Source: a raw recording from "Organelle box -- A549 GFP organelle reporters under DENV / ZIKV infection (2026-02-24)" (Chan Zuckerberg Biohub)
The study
Live human A549 lung adenocarcinoma cells, each well carrying one GFP-tagged organelle marker (MAP4, TOMM70, VPS35, ATG101, RAB11A or PEX3), were imaged in 3D every 6 h on a spinning-disk confocal in two uninfected wells, one dengue-infected and one Zika-infected.

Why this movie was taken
It is one of 17 uninfected control fields for VPS35 (wells A3 and B3; this one is B3), to set beside nine dengue and nine Zika fields. It was not chosen for what it shows. Left: GFP-tagged VPS35, a marker for retromer / endosomes, as a maximum projection that may not span the cells' whole depth; it is reduced in size, with gamma 0.7, fixed contrast and possible saturation of the brightest parts. Right: label-free phase of the same field, one plane. There are only 4 frames, at 0, 6, 12 and 18 h after the first; 0.352 µm per pixel. No virus was added to this well. Cells can move, divide or detach unseen between frames. Bleaching, drift and focus are not corrected, and fields of one well may overlap.

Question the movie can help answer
Without virus, what do the VPS35 signal and the cells look like over 18 h, and does either change?

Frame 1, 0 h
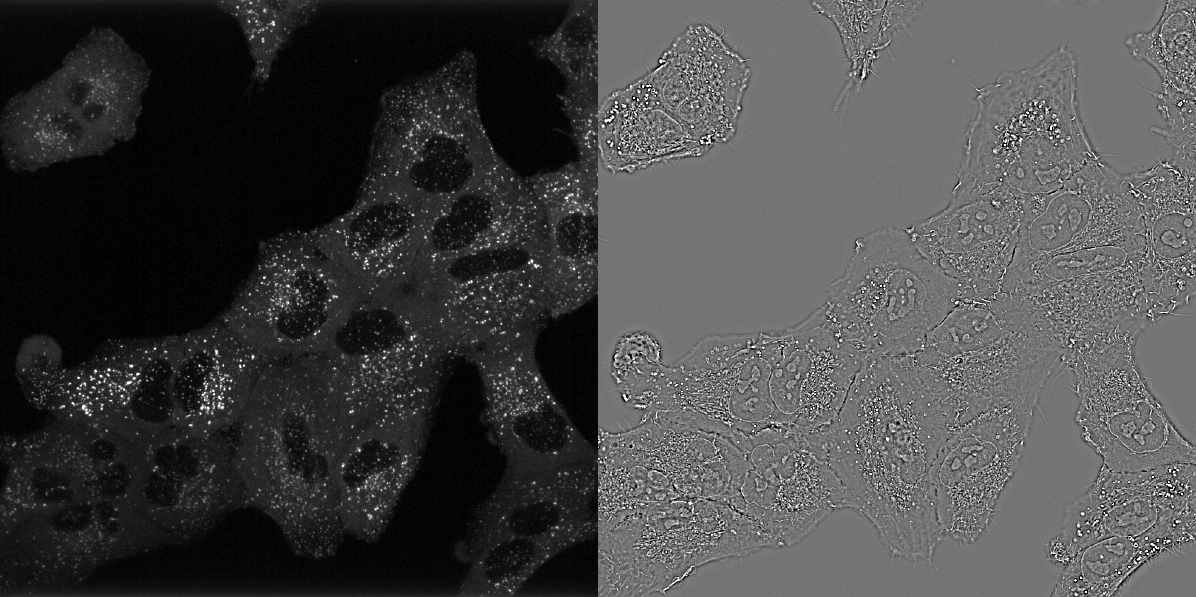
These A549 cells, an epithelial lung carcinoma line, are spread in adherent islands with open substrate still available, and their retromer is split between endosomes and cytosol. VPS35 is the scaffold of the VPS26-VPS35-VPS29 trimer. From other work, RAB7 and SNX3 help recruit it to endosomes, where it sorts receptors and transporters away from lysosomal degradation, back to the Golgi or plasma membrane. The many VPS35 puncta are therefore probably endosomes carrying retromer, and the haze between them the unbound pool. Nuclei exclude most of the signal; the dots over them probably lie above or below in the projection.

Endosomes crowd beside many nuclei, as expected if dynein gathers them near the microtubule-organizing centre, while others reach the cell margins. Cells differ: two neighbours at the island's left have especially bright puncta, whereas the separate upper-left group is hazier with fainter ones. Expression level, membrane recruitment or cell height could each explain this. Most cells are flat, with clear nucleoli in phase; several nuclei at lower left look lobed or fragmented. One rounded, mostly diffuse body at the island's edge could be a rounding cell, a dying one or a large bleb.

Without virus, the next 18 h give the baseline for endosome distribution, growth and movement.

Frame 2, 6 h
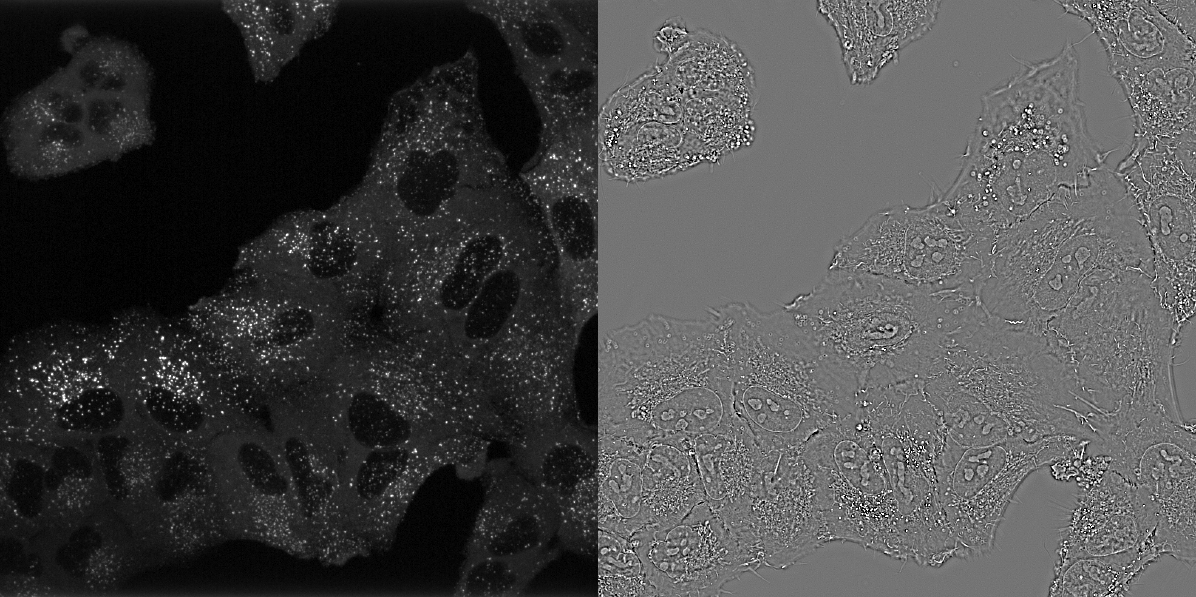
The island is spreading and closing up. Its left border has pushed roughly 7-9 µm into bare substrate, and the gaps along its right side have narrowed or nearly closed as neighbours met, most likely through actin-driven lamellipodia.

Retromer stays punctate, but its endosomes have been repositioned in the two brightest cells, probably the same pair. At 0 h their clusters lay on opposite flanks of adjoining nuclei; now both lie between nucleus and free edge, the larger turn being in the right-hand cell. Two cells further along, and cells at the lower free edge, show a similar bias, some of it already present at 0 h. In other migrating cells, the centrosome reorients toward the leading edge, and dynein would gather endosomes there; neither is labelled here. The pair's persistent brightness suggests a lasting cell-to-cell difference.

The upper-left group now holds about four nuclei, each with its own VPS35 cluster, where two clusters were clear before. Both cells probably divided and shared out their endosomes, although nuclei hidden in these thick cells, or cells entering from outside the field, are possible. Near the lower edge, two nuclei likewise replace one prominent nucleus. The left rounded body is gone and similar ones protrude elsewhere; their fate is unclear.

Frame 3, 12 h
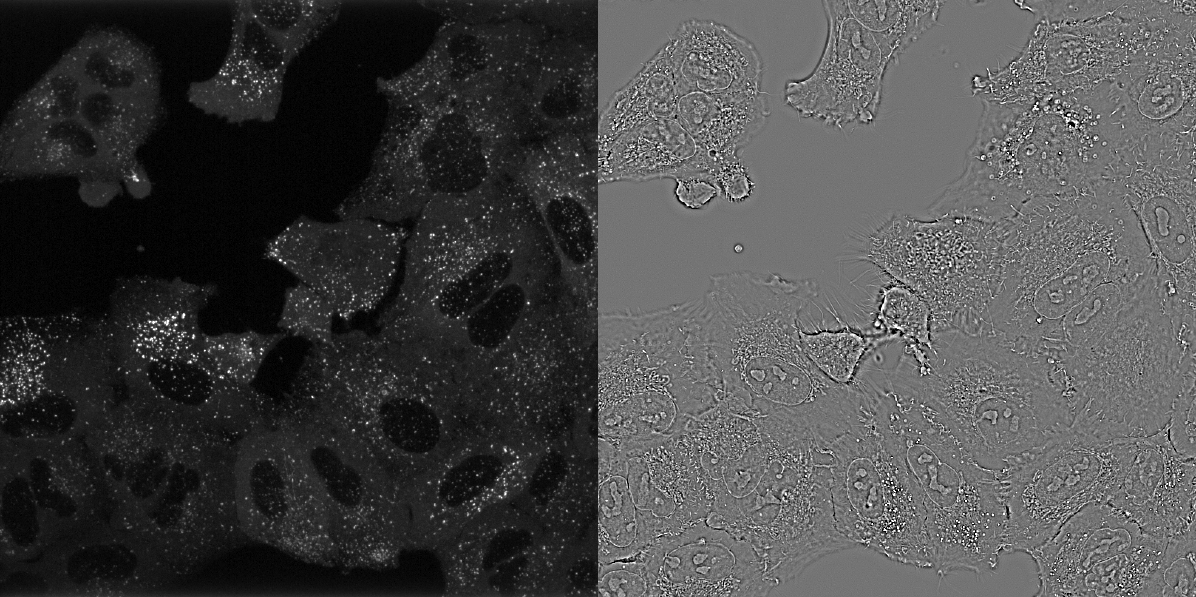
The island keeps closing gaps, but part of its free edge has reorganized, probably because a cell divided. Where one elongated edge cell sat, two small, compact cells now lie apart, joined by a thin strand with an apparent gap beside it. They look like daughters re-spreading; retraction or injury is possible, since mitosis fell between frames. Both carry VPS35 puncta, as expected if endosomes were shared out. The cell above them has contracted, leaving retraction fibres, and its nucleus no longer clearly excludes VPS35. It may be entering mitosis, or simply be thicker, with cytoplasm projected over the nucleus.

The bright-puncta pair has separated, yet the right-hand cell keeps its endosomes between nucleus and advancing edge, so its polarity and brightness persist for at least 6 h. Cells from the right and top have advanced too. The upper-left group now bears two rounded protrusions, one with a bright VPS35 focus at its base; whether they are blebs or small cells is unclear. VPS35 shows no field-wide shift from puncta to haze.

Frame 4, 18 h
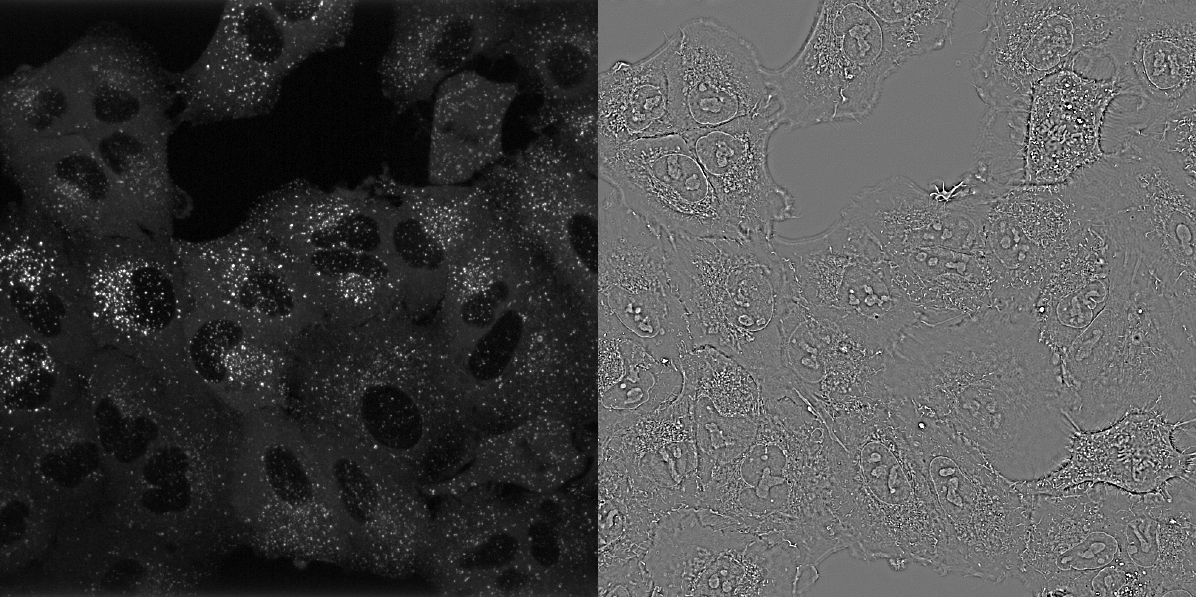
The island and the upper-left group have met, closing most of the bare substrate between them, though the gap at upper right has widened where cells drew back. The right-hand bright-puncta cell has lost most or all of its free edge, and its endosomes now crowd beside the nucleus instead of ahead of it. Contact may have reoriented its microtubules, though cell turning would look similar. Cells still bordering bare substrate at the lower edge keep denser VPS35 puncta on that side, which fits a link between free edge and endosome position.

The two compact cells seem to have re-spread as flat neighbours, supporting division over injury. Their endosomes sit beside the nuclei, and one nucleus is indented next to its cluster. Where the contracted cell lay, two nuclei are now adjacent; it may have divided, but neighbours have shifted too. Two other cells have contracted, with indistinct nuclei. The upper one lies where a large granule-rich cell was already losing its clear nuclear exclusion of VPS35 at 12 h, so it is probably that cell; mitosis, stress or simple retraction is possible. The upper-left group has flattened into four outlined cells, with only a small edge flap.

VPS35 remains punctate: without virus, cells spread, divide and rearrange while their retromer endosomes mainly change position. Puncta have thinned only modestly, from about 8 to 7 per 100 µm² since 0 h, as cell cover rose; the haze fell too, so this is no simple transfer from membrane to cytosol.

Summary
Retromer recycles receptors and transporters from endosomes, and other work shows that VPS35 cycles between these membranes and cytosol. Throughout the movie, A549 cells carry VPS35 as puncta over haze, probably membrane-bound and unbound pools.

At 0 h, spread islands leave open substrate. By 6 h, cells have advanced and narrowed several gaps, probably by actin-driven protrusion, and several edge cells hold their endosomes between nucleus and free edge. The upper-left group has gone from two clear VPS35 clusters to four, each beside a nucleus, probably because both cells divided. At 12 h, two small cells lie apart, joined by a strand, where one edge cell had been, and the cell above has contracted. By 18 h, the small cells seem to have flattened, supporting division, and paired nuclei lie where the contracted cell was. The main island now meets the upper-left group, although another gap has widened. The right-hand bright cell now holds its endosomes beside its nucleus. Microtubules, dynein and the centrosome could explain these positions, but none is labelled.

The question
The movie answers this partly. Without virus, VPS35 remains punctate in all four frames, with strong differences between cells and no field-wide shift to haze. The cells change more: cover rises from about 58% to 86% of the field as they spread, move, contract and probably divide. Meanwhile puncta thin from about 8.0 to 6.9 per 100 µm² and haze falls about 16%. Three other uninfected fields changed from +2% to −14% in puncta density, so this modest decline is within or at the edge of control variation. Thinner cells, bleaching or focus could cause it, and small changes in VPS35 amount or recruitment cannot be excluded. Endosomes move within individual cells, but the field shows no uniform switch from edge to nucleus: some free-edge cells show the bias in every frame. One field with six-hour gaps cannot establish the typical uninfected response or whether infection differs.

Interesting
1. Bright puncta may be a lasting cell state. The right-hand cell probably stays bright for 18 h, with punctate signal varying by only about 10%, and at 18 h two bright cells occupy the left border where one was evident at 12 h. Inheritance is possible, but a cell could have entered. Confidence: moderate for persistence, low for inheritance. Test: track lineages with frequent imaging, measuring total VPS35 and endosome size.

2. Free edges may orient retromer endosomes, perhaps supporting receptor recycling during migration. The bright cell's bias is clear while it has a free edge and gone by 18 h, when that edge is mostly or wholly lost; lower-edge cells that keep an edge keep the bias. Across all edge cells here and in other uninfected fields, a rough measurement found the tendency weak and inconsistent. Confidence: low to moderate. Test: label centrosomes and microtubules, make a wound, then inhibit dynein or deplete VPS35.

3. Endosomes may be partitioned and regrouped around division. The upper-left group goes from two clusters to four by 6 h. At 18 h, clusters lie on opposite outer sides of the paired nuclei where the contracted cell was, as they do in the bright pair at 0 h. These could be daughters with opposed centrosomes, or rearranged neighbours. Confidence: moderate for sharing, low for the geometry. Test: image histone, centrosome and VPS35 every few minutes in 3D.

